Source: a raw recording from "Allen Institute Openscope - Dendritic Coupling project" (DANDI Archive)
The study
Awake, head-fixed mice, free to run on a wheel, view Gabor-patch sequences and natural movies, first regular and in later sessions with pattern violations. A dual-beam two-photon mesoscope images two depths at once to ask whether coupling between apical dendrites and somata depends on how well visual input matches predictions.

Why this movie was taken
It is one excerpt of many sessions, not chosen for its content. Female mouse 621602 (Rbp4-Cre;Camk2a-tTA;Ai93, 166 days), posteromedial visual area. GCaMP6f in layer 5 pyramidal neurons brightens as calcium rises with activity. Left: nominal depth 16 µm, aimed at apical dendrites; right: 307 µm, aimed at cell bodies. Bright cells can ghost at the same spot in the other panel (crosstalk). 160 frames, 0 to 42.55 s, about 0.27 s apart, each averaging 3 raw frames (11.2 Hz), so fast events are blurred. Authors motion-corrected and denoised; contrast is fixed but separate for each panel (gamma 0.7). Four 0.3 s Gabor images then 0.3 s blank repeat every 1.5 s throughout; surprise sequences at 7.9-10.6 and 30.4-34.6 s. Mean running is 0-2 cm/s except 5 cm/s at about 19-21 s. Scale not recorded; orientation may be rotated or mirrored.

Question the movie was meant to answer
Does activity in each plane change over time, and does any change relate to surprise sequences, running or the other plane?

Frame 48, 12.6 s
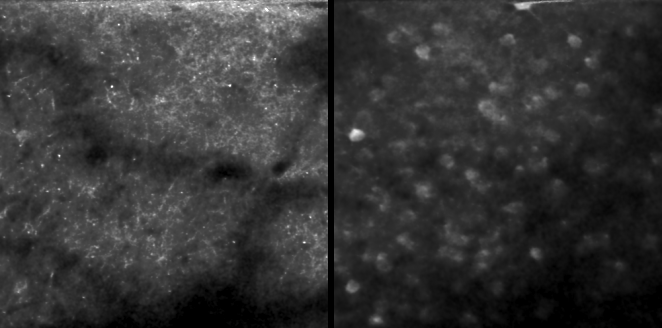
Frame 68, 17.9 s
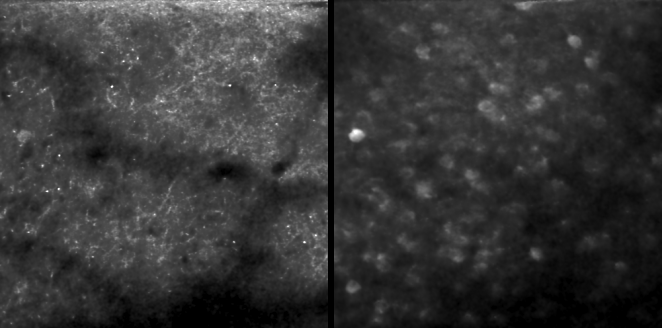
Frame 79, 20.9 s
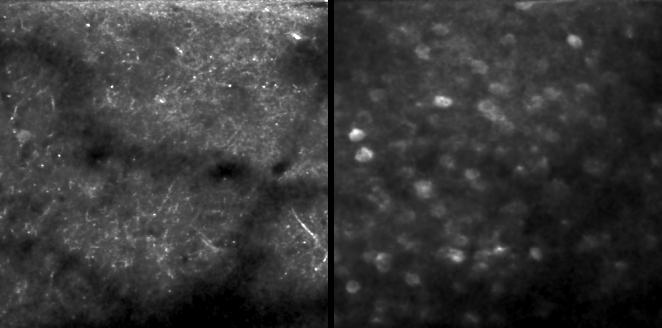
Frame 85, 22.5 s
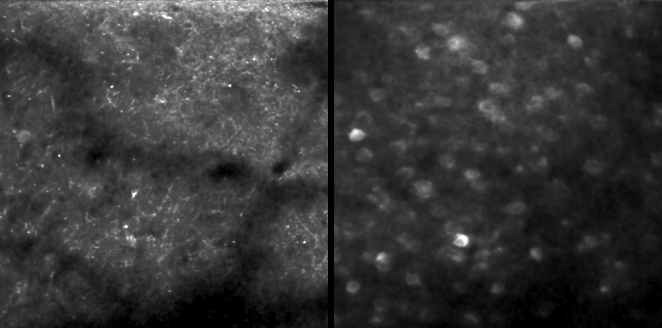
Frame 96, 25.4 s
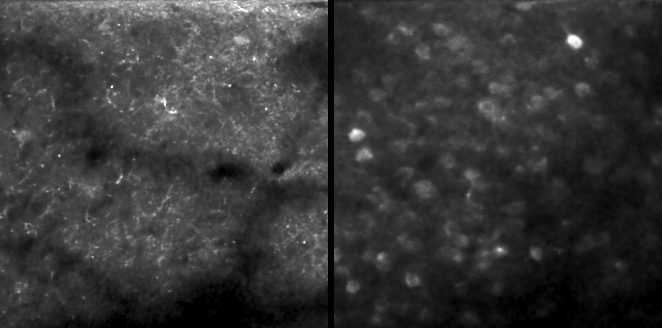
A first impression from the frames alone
One stacked soma and tuft segment shows tuft-only, soma-only and joint calcium. Frames: the branched segment flashes at 15.5-15.8 s after the soma has dimmed. The soma lights strongly at 20.9 s, late in the running bout, while the segment stays dark. Both light at 23.0 s. The branched shape and the two unpaired events argue against simple crosstalk. Established: weak somatic events can fail to reach the tuft, and tuft calcium can arise locally. Inference: the notes took the loose pairing as evidence against a shared parent, but an ascending apical dendrite can place a tuft roughly above its soma, so this may be one neuron whose compartments uncouple, possibly with running state. Two unrelated neurons that happen to overlap remain the simpler alternative.

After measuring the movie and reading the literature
The "one dendrite" lit in two different shapes
A dendrite that seemed to fire sometimes with and sometimes without the nerve cell beneath it actually lit in two different shapes, so two flashes, one each, cannot show one neuron's parts uncoupling.

What cannot be tested comes first. No trunk, z-stack, depth reading or whole-session trace is available, so whether any dendrite here belongs to the soma below is open. The footprint control I could run did not settle it.

The first reader proposed that one layer 5 soma and the tuft segment above it show tuft-only, soma-only and joint calcium, perhaps uncoupling with running. The soma fired three times, at 15.0, 20.9 and 23.0 s (+310, +603, +737). The supposed tuft-only flash follows the first, omitted event by two to three frames.

Above the soma, the flash at 15.5-15.8 s is an oblique bar with a spot below; that at 23.0-23.3 s is a wedge with a tail running the other way. The spot rises 295 units in the first and none in the second; the tail rises 199 in the second and about 10 in the first. With one event each, this is what I keep: the arms do not flash together.

Some measurements cut against two separate fibres. A punctum between the arms brightens in both flashes, and could be a branch point. With it included the footprints correlate 0.38-0.49, and 18-29% of repeat flashes at other sites match as poorly; without the punctum and soma area the correlation is 0.09. The punctum also flashes at least five times without the soma or either arm. I put different processes or depths at about 70%, separate branches of one structure at about 20%.

Running adds a confound: fine structure in the superficial plane changes across the bout, 0.86 against 0.96-0.97, without lateral shift. An axial shift is inferred; such shifts are known during running (PMC7318612).

The wedge joined the soma once, at 23.0 s, and gave 17% at 20.9 s when the soma reached 82%, which argues against plain crosstalk. But it also brightened weakly at 7.5 s without the soma, and another soma, at (216,30), matches it better (0.84 against 0.68). Superficial events 10-16 px from active somata exceed a time-shift null in this movie (p = 0.012) but not shuffling between somata (p = 0.25); three of five other movies pass both. Two other sessions of this mouse show the soma silent.

If the wedge is this soma's, missing one event is ordinary: 39% of V1 layer 5 somatic events go undetected in the tuft, and locomotion does not alter coupling (PMC6974354). No paper from this dataset was found.

Verdict: real flashes, but not a demonstrated three-state pair.

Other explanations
1. One dendritic structure with branches active separately, about 20%. For: shared punctum rises in A and B; whole-patch correlation 0.38-0.49. Against: arms exclusive; 0.09 without the punctum and soma area.

2. One neuron, soma and this whole segment uncoupling (the finding), about 5-8%. For: overlap; joint event at 23.0 s; A follows a somatic event by 0.5-0.8 s. Against: different footprints; the punctum fires at least 5 times with no soma event, unlike the near-total tuft-to-soma match in traced neurons (PMC6974354).

3. B alone belongs to the soma and the 20.9 s event did not reach it, about 25-30% (compatible with the main reading). For: joint at 23.0 s; similar tail baseline 20.9-22.5 s argues against focus loss. Main-movie excess at 10-16 px passes the time-shift test (p = 0.012). Against: it fails the permutation test that keeps event times (p = 0.25); the tail also brightened about 38 units above its median at 7.5 s with no soma event; (216,30) matches the tail better (0.84 against 0.68, soma rank 3 of 63) and (42,123) also fits (0.75).

4. Crosstalk. Tail lies outside the soma mask and 20.9 s gave 17% not 82%, so not the whole signal. A diffuse ghost may add to the blob above the soma: median gain 0.06, up to 0.33.

5. Running state. Not testable: 1 bout, confounded with focal change.

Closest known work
PMC6974354 (Francioni et al. 2019; passages opened): traced layer 5 neurons in awake mouse V1. Almost all tuft events appear in the soma; 39% of somatic events are not detected in the tuft, depending on amplitude; about 3% of tuft events are branch-specific; locomotion does not change coupling. Same: a somatic event without tuft signal. Differs: identity traced there, not here; V1 not PM. Left as new: nothing established.

PMC7318612 (Ryan et al. 2020; passages opened): running-related axial shifts of a few microns alter brightness of small structures. Same kind of confound; depth measured there, inferred here.

PMC6821494 (Kerlin et al. 2019; not opened, abstract opening): most dendritic transients coincide with global events, in motor cortex.

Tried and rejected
- Trace over pixels shared by A and B: mixes in the punctum.
- Top-of-A mask excludes B pixels, so it is biased; not relied on.
- Stacked coincidence within 8 and 14 px: includes ghosts; replaced by annuli (a check failed on a code error).
- Footprint repeatability control: did not separate A-B from ordinary repeats.
- Same-mouse sessions registered (deep-plane r 0.86 and 0.88): soma silent.
- Lateral motion: 0.15 px or less.
- Averaging and excerpting: averaging 3 raw frames blurs lags under about 0.3 s, so onset order at 23.0 s is unknown; it cannot create two shapes or the 5 s gaps. The authors' denoising could reshape weak signals (raw movie not available). The 42 s excerpt limits A and B to 1 event each. Saturated pixels 0.03%.

